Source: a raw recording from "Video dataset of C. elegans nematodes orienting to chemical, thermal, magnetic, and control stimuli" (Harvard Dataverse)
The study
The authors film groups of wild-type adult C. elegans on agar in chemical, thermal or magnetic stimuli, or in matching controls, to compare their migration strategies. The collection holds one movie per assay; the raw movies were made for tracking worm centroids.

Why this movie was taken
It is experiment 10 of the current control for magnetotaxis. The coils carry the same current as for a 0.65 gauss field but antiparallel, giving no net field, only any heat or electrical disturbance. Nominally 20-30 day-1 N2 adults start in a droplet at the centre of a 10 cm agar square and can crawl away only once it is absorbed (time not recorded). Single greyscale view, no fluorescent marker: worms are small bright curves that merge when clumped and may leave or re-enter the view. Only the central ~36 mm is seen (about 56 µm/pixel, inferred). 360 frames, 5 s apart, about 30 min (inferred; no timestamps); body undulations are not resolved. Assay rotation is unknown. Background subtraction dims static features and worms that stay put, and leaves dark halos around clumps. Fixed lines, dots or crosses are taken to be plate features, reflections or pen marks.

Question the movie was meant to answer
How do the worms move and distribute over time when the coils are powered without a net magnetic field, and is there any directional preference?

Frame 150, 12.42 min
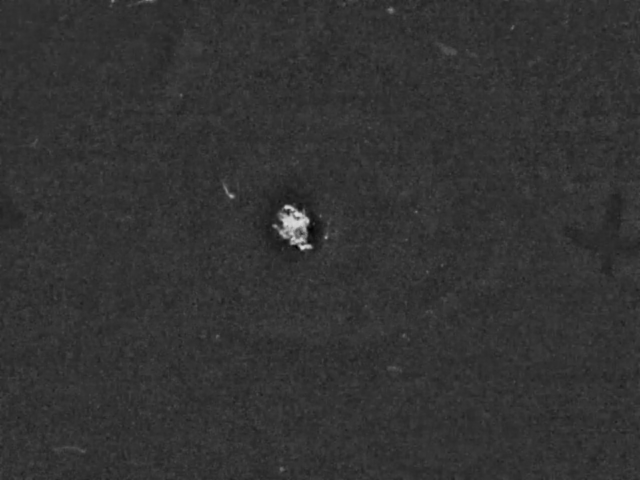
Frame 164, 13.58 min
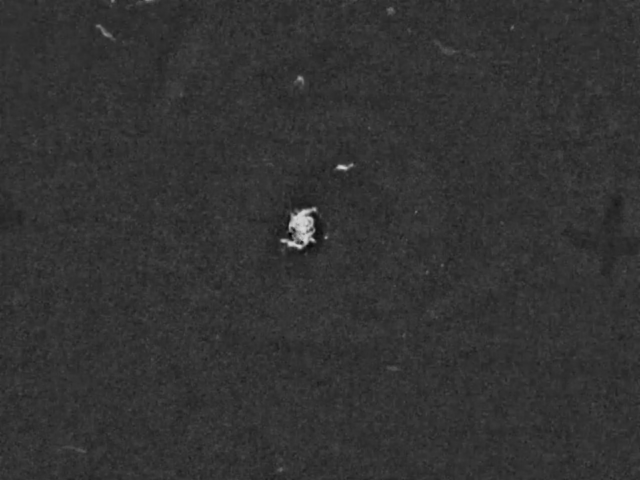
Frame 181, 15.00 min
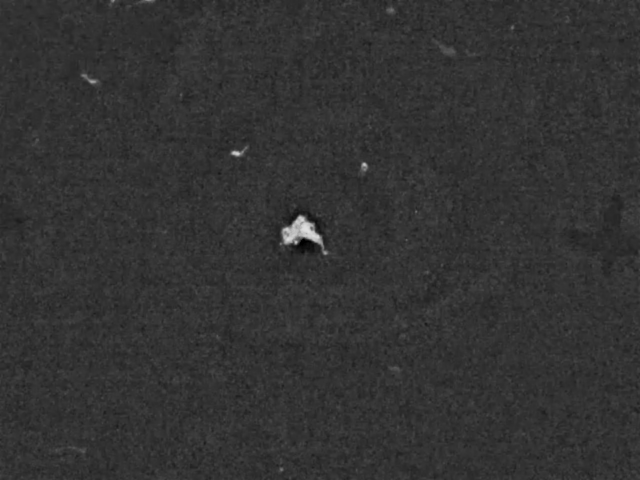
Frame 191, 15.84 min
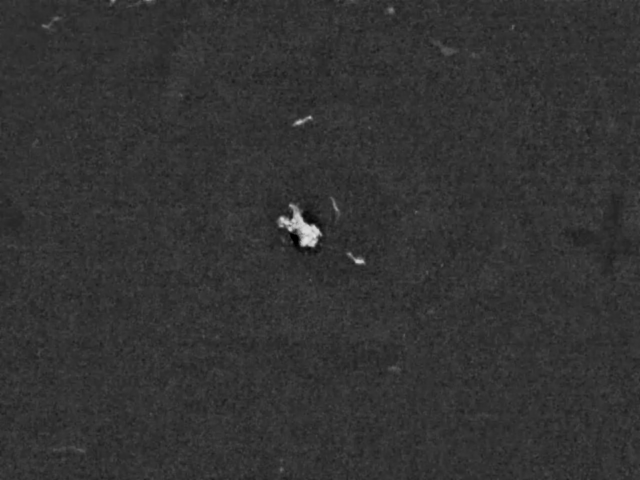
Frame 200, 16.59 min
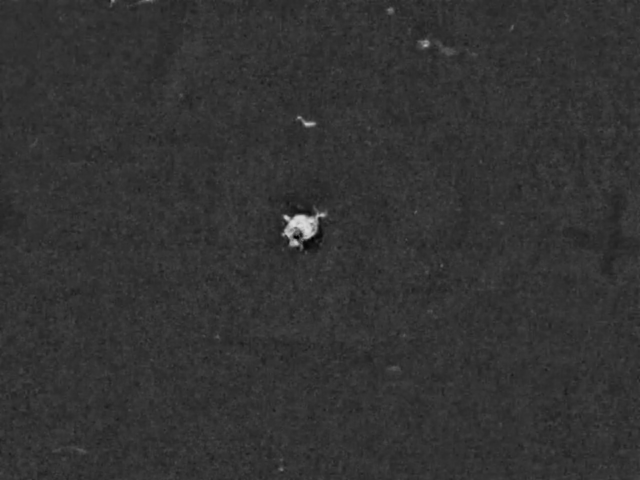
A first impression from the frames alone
Strongly one-sided dispersal in a control with no net field, weakening only at the end. Earlier tracking put nearly nine in ten positions beyond 4 mm in one half and 16 of 17 crossings of a 5 mm ring there. The sheets agree: the opposite quadrant holds little beyond short loops near the group (around 17.92 and 22.17 min). Two late runs go round toward each neighbouring quadrant. A skew this large in a sham-current plate matters because the same arena is the baseline for magnetotaxis. Candidate causes are coil heat, agar moisture or slope, residue near the mark, the first weak point in the droplet margin, later worms using earlier tracks, or chance in a few animals counted repeatedly.

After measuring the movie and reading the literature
One-sided worm dispersal on one control plate
On one control plate with no net magnetic field, the few worms that left the group nearly all went to the same side; other control plates leaned less or elsewhere, and the cause on this plate could not be identified.

The cause of this skew is untested: assay rotation, temperature and moisture are not recorded and worms lose identity in the clump. What is seen is clear. On this one plate, 92% of worm signal between 4 and 12.4 mm lies in one half, with 5% toward the cross and 4% below, by a count that needs no tracking. By tracks, 13 of 13 first crossings at 5 mm and 11 of 13 at 4 mm are in one half. The skew weakens only in the last 20 frames. Drift, background subtraction or framing are unlikely to make it, since the same method finds worms all round on CURRENTCTRL_7.

How many animals this is remains uncertain. Worms return to view, and a permissive border search finds about 15 exits and 8 entries where linked tracks found 8 and 3. For 6 to 12 independent animals the 5 mm skew has a chance of 3% to under 0.1%. Plain chance is thus not comfortable, except that this plate was picked because it looked skewed.

Five other controls were measured identically. None is as skewed; CURRENTCTRL_2 is close (0.54) but points right and up. Two of five lean weakly within 45 degrees of this plate. The plate-level resultant of the four current controls is 0.17 by pixels, 0.31 by positions and 0.58 by 5 mm crossings, all below the 0.85 needed for significance with four plates. So a shared bias is not shown, but four plates could not exclude one, and random rotation would hide a bias fixed to the coil.

The skew is present at 3 mm (R 0.56) and grows outward to 0.87 at 11 mm, so it is not simply set at departure. Turning toward the axis is 6.3 ± 4.5 degrees per step: strong steering would have been detected, weak steering not. Planted trail followers show that widespread following would have been seen, but not following by 15% or fewer. Worms go to the cross sector on four of the five other plates, against avoidance of that mark.

The best reading, about 70%, is a lean of one plate: few persistent, partly dependent worms, or a local cue. A bias shared by the coils stays at about 20%. Replication studies already treat the plate as the unit because plate mates interact, and find no orientation in their control plates (PMC9985618, PMC5898909); single worms hold a course without a cue (PMC3818405). The dataset's preprint could not be read. What remains is a time course for one plate, a reminder that one sham plate is no directional baseline.

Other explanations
(a) Bias shared by coil, current or room (heat): about 20%. For: the direction holds for over 15 min; two plates lean within 45 deg; the test has little power. Against: plates with the same coil setting lean differently in the image, where cross and dot keep their sides in 6 of 6 movies; authors report no significant temperature difference between cancelled and one-earth field, which is not the antiparallel setting, and use of a fan and random coil rotation. Random rotation also means image scatter cannot exclude a coil-fixed bias.
(b) Plate-local cue (moisture, slope, residue, droplet margin): inside the 70%, about 25%. Turning toward the skew axis beyond 4 mm is 6.3 ± 4.5 deg per step (n = 39 tracks), not different from zero; simulated steering showed the test finds a bias of about 9 deg with power 0.98 but of about 5 deg only with 0.63, so strong steering is unlikely and weak steering is open. NOFIELD_10 gave 5.9 ± 3.6. Drift along the axis (4.1 ± 1.3 px/frame) is not separable from outward drift (4.4). The skew is present at 58 px (16 departures, R 0.56) but rises to 0.73 at 90 and 0.87 at 200 px, and early downward worms did not carry on outward. It is therefore NOT shown to be set only at departure, and a droplet-margin account alone is not shown.
(c) Avoidance of the cross: about 2%. Worms enter that sector in 4 of 5 other movies (_2, _5, _7, NOFIELD_10).
(d) Reuse of earlier tracks: about 7%. Observed reuse 0.25 against a mean 0.22 when rotated. Planted followers at 15% gave 0.34 (range 0.25-0.43), 30% gave 0.37 (0.32-0.43), 60% gave 0.59: widespread following is unlikely, following by about 15% or fewer is not excluded.
(e) Imaging artefact: about 1%.

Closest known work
Nearest: PMC9985618 (opened, passages): same = groups on plates in zero field, a mean vector per plate, plate mates called non-independent, plate means not oriented (n = 26, r = 0.301, p = 0.094); differs = worms scored after reaching the plate edge, at least 30 per plate, no time course in the passages read. PMC5898909 (opened, passages): same = antiparallel-current controls, plate as unit, no preference (24 plates per setting, r 0.10 and 0.11); differs = end-point at 1 h. PMC3818405 (opened, passages): same = persistent headings with no stimulus; differs = one worm per plate, no correlation between successive worms on one plate. PMC4525075 and PMC5898907, opened in passages: per-worm pooled random migration in cancelled field; precautions against heat. What is left as new is only the time course of a skew on one sham plate.

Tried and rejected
A 14 px linking gate broke nearly all tracks; widened to 26 px as worms move about 15 px per frame, and cross-checked by an untracked pixel count. Linked tracks undercount edge events (8/3 against about 15/8). Core area rises as the clump spreads (585 to 792 px), so it cannot count worms left. Strict once-per-worm counting was not possible. A check stopped with a script error before its last two tests; they were rerun in a check. An earlier version of this report said the skew is set at departure and that no other current control shares its direction; both were too strong and are withdrawn.

